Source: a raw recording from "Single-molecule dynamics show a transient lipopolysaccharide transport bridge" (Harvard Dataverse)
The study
The authors label one subunit of the machine (LptA, B, C, D or E) with dye in bacteria (inferred to be live Escherichia coli) and follow single molecules by TIRF, which lights only the cell side next to the coverslip. These proteins carry LPS from the inner to the outer membrane.

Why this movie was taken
It is one of many tracking recordings comparing conditions, with controls. Grey spots are labelled LptA, the periplasmic subunit; the file name says 'JFdye', exact dye unknown. Cells carry arabinose-inducible LptC(G153R), a mutant with disrupted LptA binding, here induced (dose unknown); '1850-20min' in the name is unexplained. Single panel, no cell outlines, no stimulus during filming. 150 frames, 0.10 s apart, 0 to 15.2 s, the start of a 51 s recording. Spot-rich 30.7 µm crop, 0.080 µm per pixel after 2x enlargement; lightly smoothed, static background subtracted, fixed contrast, no bleach or drift correction. Spots can vanish by bleaching, blinking or leaving the lit zone; some may be dye on the glass. Brightness and spot counts are not comparable between movies. Not chosen for its content, so it may be uneventful.

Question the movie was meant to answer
How do individual LptA molecules behave, moving or staying in place, and for how long, when LptC(G153R) is induced?

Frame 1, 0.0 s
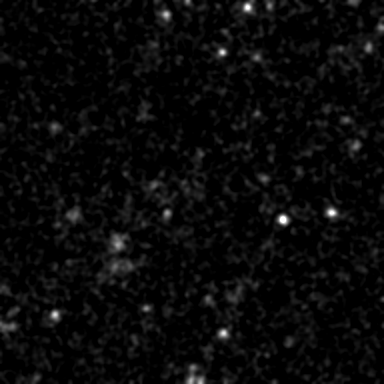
LptA is the periplasmic part of a machine that carries newly made LPS to the cell surface. From other work, LptB2FG uses ATP to pull LPS from the inner membrane and pass it through LptC to LptA. LptA's stacked β-jellyroll domains form a bridge to LptD/E in the outer membrane, and LPS is pushed along it. An LptA molecule in a bridge should be held nearly still, while a free one should diffuse through the periplasm. LptC(G153R) binds LptA poorly but could still occupy LptB2FG, so inducing it probably competes with normal LptC and removes docking sites at the inner membrane. The experiment asks how much LptA then stays in place, and for how long.

At the start, roughly ten labelled LptA spots are compact and clear, several of them bright, as expected if each molecule barely moved during the exposure. Fainter, broader patches, including two neighbours each about 2 µm across, could be LptA moving within a cell during the exposure, several overlapping molecules, or out-of-focus signal. Both bound and mobile LptA may therefore be present, but one frame cannot establish mobility. Without cell outlines, the brightest, most compact spots could also be dye on the glass.

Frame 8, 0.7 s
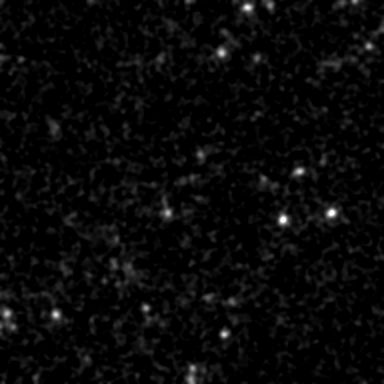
Two behaviours of LptA now separate. At least eight compact spots, including the two brightest, stay within about 0.2 µm of where they began for 0.7 s. A freely diffusing periplasmic protein would probably cover a micrometre or more in that time, so these molecules are held, perhaps in LPS bridges that still have normal LptC, or on LptD/E alone. Dye stuck to the glass would look the same.

The two neighbouring diffuse patches instead redistribute from frame to frame within the same few micrometres, then fade almost to background by 0.7 s. That fits a few mobile LptA molecules confined in one cell's periplasm and then bleaching or leaving the lit zone, although out-of-focus signal remains possible.

One compact spot near the top and a weaker one beside the patches last through 0.2 s and are gone by 0.4 s. Unbinding, bleaching and blinking could each explain this, so their disappearance alone does not give a binding lifetime.

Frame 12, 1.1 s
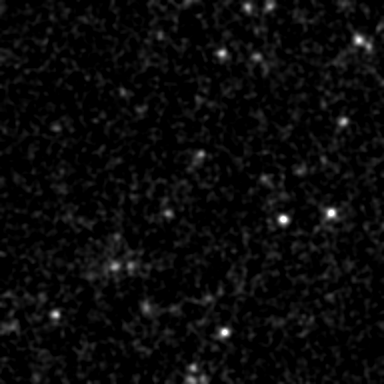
LptA molecules now appear to arrive at fixed sites as well as leave them. On the right, above the two brightest spots, a faint LptA signal at 0.8 s brightens by 1.1 s while staying within about 0.3 µm. Near the upper right, another becomes visible at 1.0 s and brightens at 1.1 s, about 0.9 µm from a persistent spot. Mobile LptA being captured by a bridge or by LptD/E would look like this, but so would dye recovering from a dark state or a molecule entering the lit zone.

In the lower left, two compact LptA spots about 1.2 µm apart sharpen amid haze. Both sites were already lit at 0.0 s, the left one in almost every frame since, so these are held molecules inside a region that also contains mobile LptA, rather than new arrivals. The right one is intermittent, so brief stops or blinking are both possible.

One bright LptA above the brightest pair dims abruptly after 0.7 s, leaving faint signal in place, and a spot at the left edge fades. At least six others, including the brightest pair, remain fixed. Some LptA is therefore probably still held despite LptC(G153R), unless these spots are dye on the glass.

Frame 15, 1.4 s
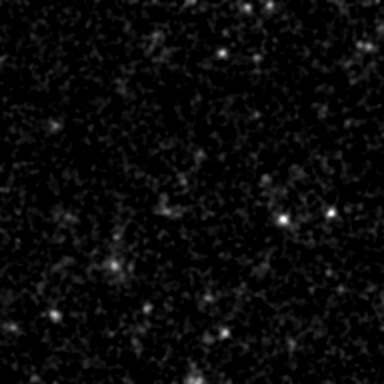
LptA's stays at several sites now look short or interrupted, while a core of molecules remains held. The LptA that brightened above the brightest pair by 1.1 s dims at 1.2 s and is nearly gone by 1.4 s. Brief capture and release would fit, but so would blinking.

In the lower left, the left-hand LptA almost dissolves into haze at 1.3 s and is bright at the same site at 1.4 s. Another LptA about 4 µm away, below and to its right, does likewise. Such quick returns favour blinking or a brief excursion over lasting departure, so counting each gap as unbinding would understate residence time.

Near the centre, a compact LptA weakens and blurs at 1.3 to 1.4 s without leaving its site. In the upper right, the longer-lived molecule keeps its level while its newer neighbour falls to about half at 1.3 s and stays at that level, as if one of two dyes had switched off or the molecule had loosened. The brightest pair and at least four others stay fixed, bound or stuck to glass.

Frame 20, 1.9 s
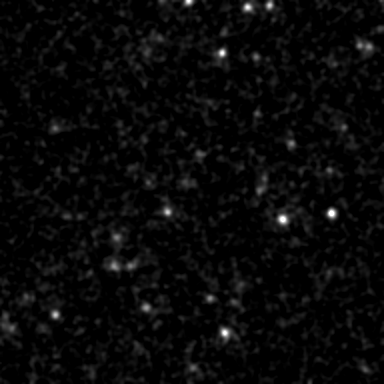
LptA keeps returning to the same sites, so most gaps here look like blinking or brief loosening rather than lasting release. The central LptA stays at its site through every frame and is compact and brighter by 1.9 s. The fixed LptA near the lower centre dims at 1.5 to 1.6 s and recovers in place, and the upper-right neighbours blur at 1.6 s, then resolve again by 1.9 s.

The lower-left pair does the same against a hazier background. At 1.7 s both LptA spots weaken amid haze spanning 1 to 2 µm, yet signal remains at both sites, and by 1.9 s they are compact again, about 1.2 µm apart. This fits two held molecules with fluctuating dyes in a cell where other LptA diffuses, better than one molecule alternating between diffusion and docking.

A new LptA condenses from haze above the brightest pair at 1.8 to 1.9 s, too briefly to call capture. The brightest pair has now stayed fixed for 1.9 s, still either bound or on glass.

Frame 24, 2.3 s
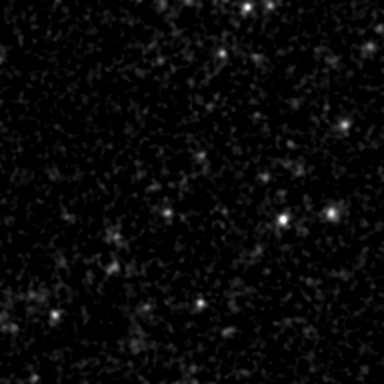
LptA in the lower centre now hints at a held molecule coming loose. One LptA has kept a faint fixed site there since 0.0 s; its signal weakens at 2.0 s, shows slightly displaced at 2.2 s, and by 2.3 s a brighter compact spot stands about 0.7 µm to one side, while the old site is dark. Loosening followed by slow movement would do this, though one dye switching off as a neighbour switches on would too. Another LptA about 2.5 µm away brightens at 2.1 s and fades by 2.3 s. At 2.2 s both are lit together, so a single molecule hopping between them is unlikely. Just below, the fixed LptA drops at 2.0 s, returns at 2.1 s and weakens again.

In the lower-left pair the left LptA stays at its site throughout, while the right is intermittent. On the right, a faint LptA holds its position from 1.9 s and brightens only at 2.3 s, so its brightening need not mean new capture. One upper-right neighbour is lost after 1.9 s.

The brightest pair remains fixed. Its right member dims and broadens slightly while the left stays sharp, perhaps from local wobble or an overlapping molecule.

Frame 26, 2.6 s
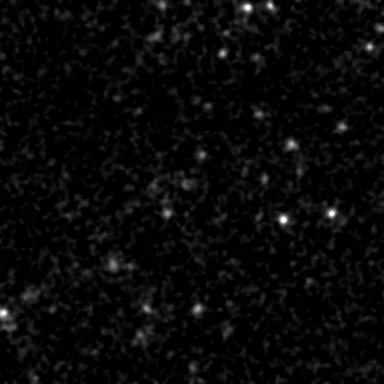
LptA mostly keeps its sites, but one of the held molecules now seems to shift. The lower-centre LptA steps about 0.5 µm down and slightly left over 2.3 to 2.6 s while dimming and broadening. The brightest pair does not move, so drift is not the cause. A loosened attachment or slow movement of a membrane-anchored partner could explain the shift; so could one molecule fading as another appears beside it.

Farther left, a compact LptA stays put through 2.4 s and is lost by 2.6 s, as another brightens at the left edge about 4 µm away. Weak signal was already there at 2.4 s while the first was still visible, so these are probably two molecules rather than one relocating. Bleaching could equally explain the loss.

On the right, a faint LptA brightens at an unchanged site, consistent with capture or dye recovery. The brightest pair's right member is sharp again, making its earlier broadening transient. Nearby lower-left haze keeps redistributing, consistent with mobile LptA.

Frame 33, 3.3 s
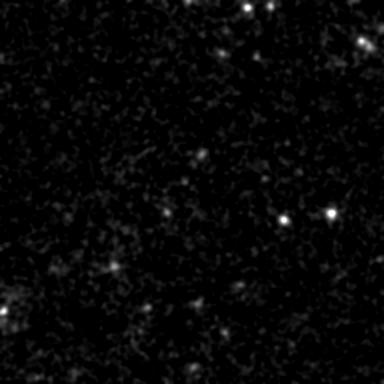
Several LptA molecules stay in place for only tenths of a second while others hold. In the lower left, one LptA brightens at an already faint site and another sharpens out of haze, within 0.4 µm of where a brighter molecule was lost by 2.6 s. It stays within about 0.2 µm through 3.0 s, then is gone at 3.1 s. Above the brightest pair, an LptA flares at 2.7 s, dims at once, shifts about 0.3 µm and is lost by 3.1 s. Brief docking and release would produce this, perhaps at sites occupied by LptC(G153R), but bleaching or blinking remains possible.

At the upper right, a neighbour reappears at 3.2 s, about 0.8 µm from the persistent LptA. This is close to the earlier neighbour's spacing, so the site may be reoccupied, or the same dye may have recovered.

The lower-centre LptA that seemed to shift does not settle: it wanders back and forth within about 0.5 µm. A held LptA of similar brightness nearby scatters by only 0.03 µm per axis, against about 0.15 µm here, so the motion is real and fits LptA tethered to a slowly moving partner. The brightest pair has now been fixed for 3.3 s.

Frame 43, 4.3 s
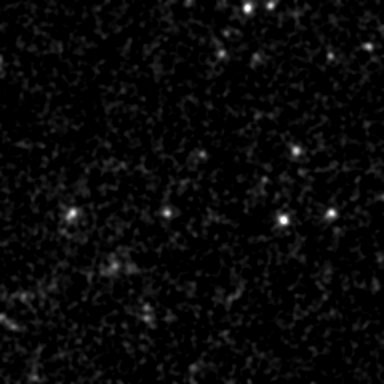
LptA molecules newly settle, or their dyes switch on, while several earlier stays end. Two spots stand out from 4.0 s, one above the brightest pair and one about 3 µm left of the upper-right neighbours. Both brighten at 4.1 s and shift a few tenths of a micrometre by 4.3 s. Held LptA elsewhere scatters by only 0.03 to 0.04 µm per axis, so this is real movement, consistent with loose docking on a partner that moves slowly in its membrane. A third LptA lights on the left at 4.2 s and brightens at 4.3 s, too late to judge capture.

Losses are as frequent: the brighter upper-right neighbour is gone by 3.6 s, and the left-edge LptA, fixed until 4.1 s, gives way to a weak streak about 1 µm long. Release into diffusion would fit, but a second weak spot was already beside it. One lower-centre site vanishes, then lights again at 4.1 s for one frame, favouring blinking or reoccupation over a single lasting departure.

The brightest pair stays fixed through 4.3 s, still either bound or on glass; its right member dims in place.

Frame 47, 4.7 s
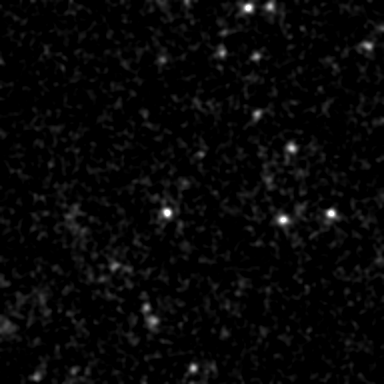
LptA's attachments here range from fleeting to mobile to firmly held. The left-side LptA seen at 4.3 s creeps about 0.4 µm as it dims from 4.5 s. By 4.7 s only a weak trace remains at its last position, beside a second faint site that was lit earlier. This could be loosening, but a fading dye is as likely, and the remaining trace argues against a clean release.

The LptA that appeared left of the upper-right neighbours shifts about 0.7 µm as it fades at 4.4 s, then is lost. In the lower centre, the lower of two LptA spots creeps about 0.4 µm sideways over 0.4 s while its neighbour stays put, so drift is not the cause. The LptA above the brightest pair also shifts about 0.4 µm, then settles. Held spots scatter by only 0.03 to 0.04 µm per axis, so these are real movements, as expected for LptA tethered to a slowly moving membrane partner.

The left-of-centre LptA is now about twice as bright as at the start, at an unchanged site, as if a second dye had switched on or a second LptA had joined it. A bottom one also brightens in place. The brightest pair remains fixed.

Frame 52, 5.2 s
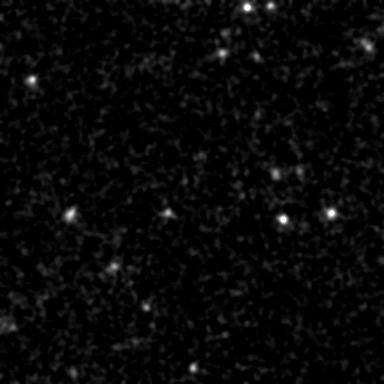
LptA keeps reusing sites and creeping between them. On the left, the weak trace left at 4.7 s brightens in place from 4.9 s and moves about 0.5 µm by 5.2 s. This is probably the same molecule throughout, its dye dimming for a few tenths of a second rather than LptA being released and re-docked.

Above the brightest pair, the LptA that had settled flickers in place and is lost at 5.2 s. A weak spot about 2 µm below stands out then, but that site was already lit from 4.4 s, so a hop between them is not needed. Beside them, an LptA that had kept a faint fixed site starts to move at 4.7 s, brightens at 4.8 s and is about 0.9 µm away by 5.2 s, suggesting a held LptA that loosened onto a mobile partner, though two dyes could mimic the start.

One LptA near the upper right lights for a single frame at 4.8 s, and another on the upper left lights at 5.1 s and is bright by 5.2 s. The lower-centre LptA that crept fades by 5.1 s while its neighbour stays. The left-of-centre LptA drops back to its original brightness at its site, so it lost one dye of two or a partner, not its attachment. The brightest pair stays fixed.

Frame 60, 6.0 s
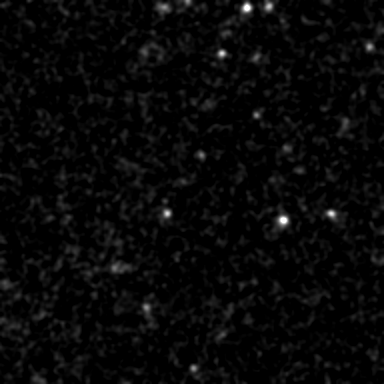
Two LptA stays end on the left, by different routes. The one level with the brightest pair creeps about 0.5 µm between 5.2 and 5.7 s, weakens to a faint streak at 5.9 s and is lost by 6.0 s. Its path since it lit at 4.2 s fits diffusion at roughly 0.1 µm²/s, too slow for free LptA in the periplasm and suited to a partner moving in a membrane. Release or bleaching could end it. The upper-left LptA holds its site, flickers at 5.6 s and is gone by 5.9 s, with nothing favouring unbinding over dye loss.

Above the brightest pair, the upper LptA lost at 5.2 s is faintly back at 5.3 s and bright by 5.5 s, about 0.4 µm from where it was last seen, so this gap was a blink. It then creeps about 0.8 µm by 5.9 s and dims without disappearing. Below it, the LptA that had left its fixed site creeps a further 0.5 µm and is lost after 5.6 s.

The lower-left LptA spreads and partly regathers around one spot, consistent with a held molecule amid mobile ones. Two faint central sites sharpen in place. An LptA at the top border lights at 6.0 s. The brightest pair remains fixed, its right member dimming at 6.0 s.

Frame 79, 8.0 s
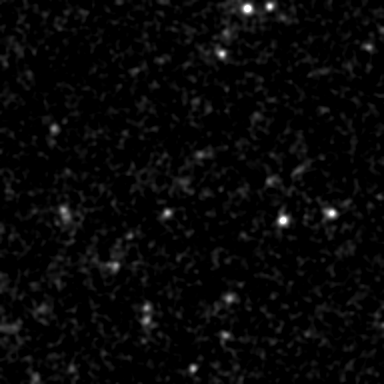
LptA reuses docking sites here, and two bright stays last about a second or less. Above the brightest pair, an LptA that has crept within about 1 µm since 4.0 s, with one brief gap, brightens sharply at 6.5 s, shifts about 0.3 µm by 6.9 s and vanishes by 7.2 s. A separate LptA about 2.6 µm away flares at 6.2 to 6.3 s and is gone by 6.6 s. Because the first was lit throughout, this is not one molecule hopping; a second dye or a second LptA joining the creeping one fits better. At the top border, another LptA bright from 6.1 s shifts about 0.5 µm and is nearly lost by 7.2 s.

On the left, an LptA visible again from 6.6 s, at a site faintly lit in the first seconds, holds within about 0.2 µm through 8.0 s, consistent with capture or dye recovery. Level with the brightest pair, signal near an earlier site shows at 6.6 s, is lost at 6.9 to 7.3 s and returns by 7.7 s, so blinking or reoccupation is plausible.

The brightest pair's right member steps down at about 6.1 s to the level of other single spots and back up by 7.3 s, at an unchanged site. It probably carries more than one dye, one of them dark for about a second, so this was not detachment.

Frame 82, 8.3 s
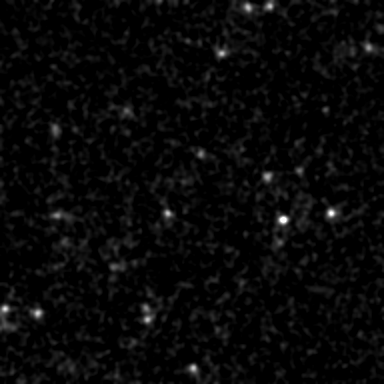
LptA is lost from two sites in the lower centre just as it condenses at two others in the lower left. The lower-centre molecules, about 3 µm apart, are compact at 8.1 s. By 8.2 s the upper one smears into a faint streak and the lower one weakens, and by 8.3 s both are gone. The smear favours release into the periplasm for the upper molecule, whereas the lower could simply have bleached or blinked.

In the lower left, haze persists until two compact LptA spots stand out at 8.3 s, about 2.7 µm apart. The right one was already faintly lit within about 0.5 µm, so docking, slowing or dye recovery all fit, and one frame is too short to call capture.

The left-side LptA level with the brightest pair creeps about 0.7 µm and spreads into a weak streak, consistent with a loose, mobile attachment. At the upper border, one bright LptA dims abruptly in place, more like dye loss or blinking than detachment. The brightest pair stays fixed.

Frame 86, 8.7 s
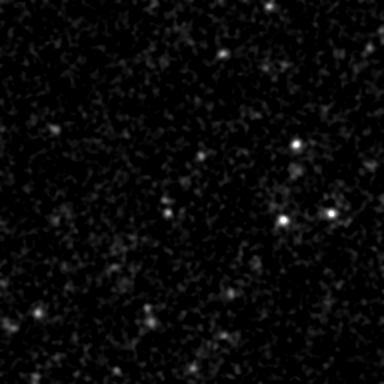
LptA settles, or its dye recovers, at one site above the brightest pair. A compact LptA, faint there at 8.5 s, brightens over the next two frames while staying within about 0.2 µm. At 8.3 s two LptA spots lay below this site; the brighter one is lost by 8.4 s, and shifting haze fills the few micrometres between until 8.6 s. Mobile LptA slowing and docking in one periplasm would fit, but the haze cannot be linked to the new spot, and two dyes remain possible.

At the upper border, the bright LptA that dimmed at 8.3 s is dark from 8.4 s, ending a stay of more than 8 s that began before filming. It went in place within two frames, with no creep or smear, as a bleaching dye would.

In the lower left, the right-hand LptA stays fixed through 8.7 s, which strengthens the case for capture or a recovered dye at a held site; the left one weakens at 8.4 s and is gone by 8.5 s. Two weak lower-centre LptA spots reappear at 8.4 to 8.5 s and hold, with spacing close to the pair lost at 8.3 s, so blinking or reoccupation weakens my release reading. The left-side LptA regathers at 8.4 to 8.5 s, still creeping, then disperses into haze by 8.6 s, consistent with loose attachment.

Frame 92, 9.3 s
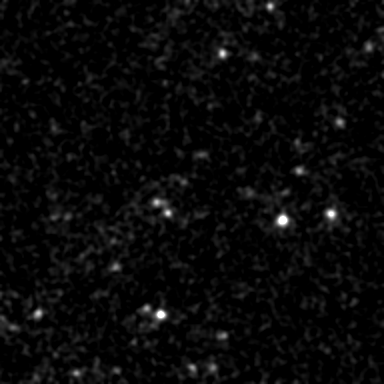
LptA holds at the site above the brightest pair for about 0.7 s, then is largely lost. The molecule that brightened at 8.7 s is brightest at 8.8 to 8.9 s, dips at 9.0 s, partly recovers at 9.1 to 9.2 s about 0.4 µm away, and is only faint by 9.3 s. A short, loose capture then release would fit, but dye fluctuation would too. About 2 µm below, LptA brightens at a site that was already faintly lit and stays put from 9.0 to 9.3 s. It overlaps the upper molecule through 9.2 s, so this is a second LptA docking or recovering its dye rather than the first one moved.

The lower-left LptA has now held its site for about 1 s, supporting a lasting attachment. In the lower centre, one of the two returned LptA spots weakens to near background from 8.8 s and the other is on again from 9.0 s, more like blinking or repeated brief docking than lasting release.

Several LptA spots appear only at 9.3 s, including a bright one in the lower part of the field, too late to judge capture. The brightest pair stays fixed.

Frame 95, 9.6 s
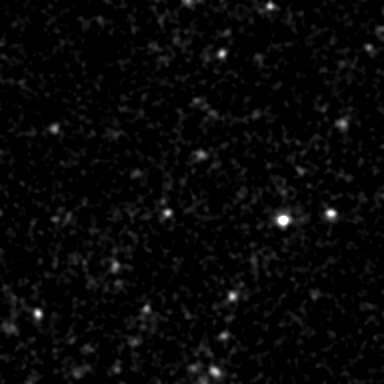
Some LptA stays are ending within tenths of a second while others begin. The bright lower-field LptA that appeared at 9.3 s holds exactly still at 9.4 s and is gone by 9.5 s, while its neighbour about 1.2 µm away stays put. This loss, with no smear or creep, fits bleaching or blinking as well as a quick release. Another LptA, first faint at 9.4 s, is compact by 9.6 s after shifting only about 0.3 µm; it overlaps the lost one and lies nearly 6 µm away, so it is a different molecule docking or recovering its dye.

Above the brightest pair, the two LptA sites 2 µm apart are both weakly lit at 9.4 s; the upper shows at 9.5 s and the lower at 9.6 s. Because both are lit together at the start, two dim dyes explain this better than release from one to the other.

On the upper left, LptA brightens at a faintly occupied site. The lower-left LptA has held for about 1.3 s. The left-of-centre LptA has kept its site for all 9.6 s, and the brightest pair stays fixed.

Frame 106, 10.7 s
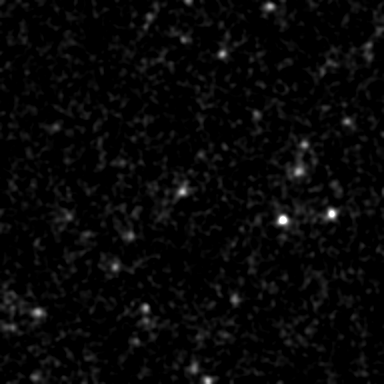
One of the longest LptA stays ends here. The left-of-centre LptA, at its site since 0.0 s, halves at 9.7 s and falls to background at 9.8 s without moving. Only weak signal flickers there afterwards, so dye loss is at least as likely as unbinding. The persistent upper-right LptA, also held since the start, drops abruptly in place at 10.7 s. About 2 µm from the left-of-centre site, a new LptA lights at 10.6 s and is bright by 10.7 s, about 0.7 µm from a faint fixed neighbour.

Above the brightest pair there are at least two molecules. The upper LptA lights at 9.8 s, weakens, and by 10.7 s has crept about 0.6 µm; the lower, about 2 µm away, brightens at 10.2 s without leaving its site, and both are lit together at 10.5 and 10.7 s. A held and a slowly mobile LptA thus lie close together.

In the lower left, one LptA stays near its site from 10.0 to 10.5 s, then is lost, while its neighbour has held for about 2.4 s despite flickering. LptA thus shows short and longer stays close together, though bleaching could end either. The brightest pair stays fixed.

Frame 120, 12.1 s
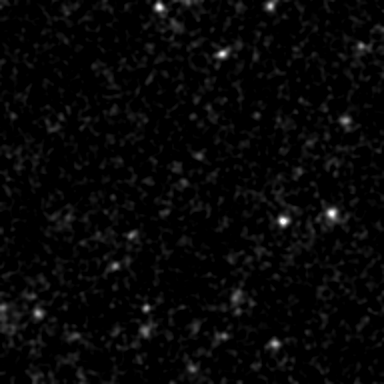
LptA in this interval is mostly held or slowly mobile. The central spot that lit by 10.7 s stays within about 0.1 µm through 10.9 s, halves at 11.0 s and is then lost, a stay of about 0.4 s. What remains nearby is a faint LptA site about 0.7 µm away, and a second lies about 2.5 µm away; both have been lit since the start. The second brightens at 11.9 s and weakens by 12.1 s in place, and the weak streak between them at 11.6 s is no stronger than background, so no molecule is seen crossing.

Above the brightest pair, the upper LptA creeps a further 0.3 µm by 10.9 s, then holds its new place until it is lost abruptly by 11.7 s. The lower one stays at its own site throughout. At the upper right, the long-held LptA does not recover, while the site 0.8 µm away is lit in most frames from 11.1 s.

Near the top border, an LptA drifts about 0.5 µm from 10.9 s and is bright at 11.9 to 12.1 s. Its path fits about 0.06 µm²/s, again slow enough for a membrane partner rather than free LptA. The lower-left LptA has held for about 3.8 s, and the brightest pair stays fixed, either bound or on glass.

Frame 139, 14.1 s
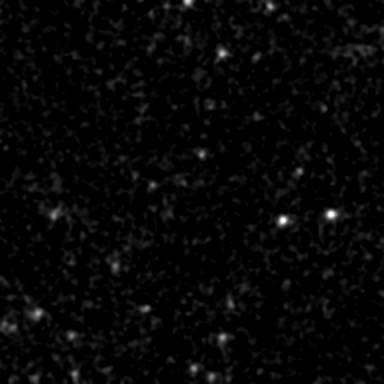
LptA at the upper right shows a possible change from slow to free movement. It wanders within about 0.4 µm of its site through 13.9 s, dims out at 14.0 s, and at 14.1 s a faint streak about 3 µm long lies there instead. Release into one cell's periplasm would do this, though bleaching beside a second mobile molecule remains possible.

At the top border, the bright LptA that had been drifting wanders a few tenths of a micrometre, is brightest around 13.0 s and is lost after 13.8 s, a slowly mobile stay of about 3 s that ends abruptly. On the left, LptA relights at 12.2 s at a site used before, stays fixed as it fades and is lost by 13.8 s, so either a brief docking or dye recovery and loss. Below it, two LptA lie about 2.8 µm apart; the upper, fixed since about 11 s, is lost by 13.0 s while the lower keeps its site.

Above the brightest pair, the upper site relights within about 0.3 µm at 12.4 and 13.8 s, favouring blinking or reuse. The lower-left LptA has held for about 5.8 s, its brightness varying, and the brightest pair stays fixed, so some attachments, unless on glass, last seconds despite LptC(G153R).

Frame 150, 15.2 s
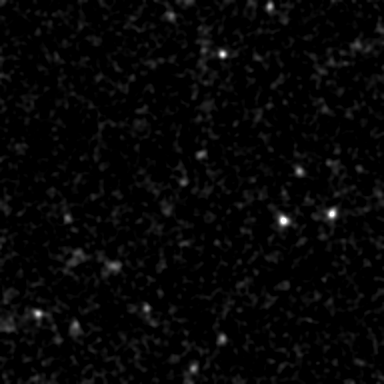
LptA still divides into molecules held for seconds and molecules that loosen or disperse. In the lower left, the long-held LptA stays fixed for a stay of nearly 7 s. Its neighbour about 3 µm away flickers at one site, peaks at 14.7 s, then by 15.2 s dims, elongates and has shifted about 0.6 µm, perhaps as a loosening attachment. Above them, an LptA is lost after 14.1 s and a compact spot shows about 1.2 µm away at 15.1 to 15.2 s, but that second site was faintly lit from 14.0 s, so separate dyes fit better than diffusion and re-docking.

At the upper right, the streak is not sustained, and only a weak spot lies there at 15.2 s, so my release reading should be more tentative. Above the brightest pair, the lower LptA weakens and relights in place at 14.9 and 15.2 s, again favouring blinking or site reuse, while the upper site stays dark.

The brightest pair has stayed fixed for all 15.2 s, bound or on glass. Lasting attachment under LptC(G153R) therefore remains plausible, but the mutant's effect needs comparison with uninduced cells.

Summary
LptA forms the periplasmic bridge that carries LPS from LptB2FGC in the inner membrane to LptD/E in the outer membrane. From other work, LptC(G153R) binds LptA poorly, so inducing it should leave fewer inner-membrane docking sites. Over 15.2 s, labelled LptA showed three behaviours. Some molecules held their sites, scattering by only 0.03 to 0.06 µm per axis. Several did so throughout, including the brightest pair and one near the top; others held for seconds, such as the top-border LptA (to 8.3 s), the left-of-centre LptA (to 9.7 s) and one in the lower left (from 8.3 s, nearly 7 s). Some crept within about 1 µm at roughly 0.05 to 0.15 µm²/s for one to three seconds (4.2–5.8, 4.0–7.1 and 10.9–13.8 s). The rest formed haze, which summed over the movie traces narrow lanes several micrometres long, as expected for mobile LptA filling rod-shaped cells. Stays of only tenths of a second also occurred (9.3–9.4 s). Many sites dimmed and relit in place. Clear spots per frame fell by roughly a third, probably mostly by bleaching; nothing else suggests a trend.

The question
The movie answers this partly. When LptC(G153R) is induced, some LptA stays in place for seconds (compare 0.0, 9.3 and 15.2 s), some for tenths of a second, some creeps slowly, and some diffuses. True binding times cannot be read directly, because bleaching and blinking also end stays, relighting may be a second molecule, and the longest stays outlast the excerpt. Two long stays ended in place without creep (8.3 and 9.7 s), as bleaching would. The steadiest spots could be dye on glass: a sister recording with cell outlines has some fixed spots off the cells. Apparent hops between sites almost always had the second site already lit, so none is secure. An uninduced recording also contains held and brief spots, so their presence alone does not show the mutant's effect; that needs calibrated comparison.

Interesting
1. Dim LptA sites recur at the same places for 15 s, for example the lower site above the brightest pair, two near the centre and one in the lower centre. They could be stable outer-membrane LptD/E docks or persistent bridges with flickering dyes, or dye on glass. The recurrence is certain, its cause is not. Two-colour imaging with LptD or LptE, and fixed cells to measure blinking, would test this.

2. Creeping LptA is slower than a free periplasmic protein yet clearly not fixed, since equally bright held spots move far less. In E. coli, inner-membrane proteins generally diffuse while outer-membrane proteins are held in islands (PMC5852019), so it may be riding an inner-membrane partner, perhaps LptB2FG with normal LptC or residual binding to the mutant. The movement is fairly certain, the partner a guess. Tracking LptA with LptB or LptC in two colours would show whether they move together.

3. In the lower left, a compact LptA holds one site in nearly every frame, inside haze that comes and goes. One cell may hold bound and mobile LptA together. My confidence is moderate. Cell outlines, sparser labelling and an LptA mutant unable to dock would test it.

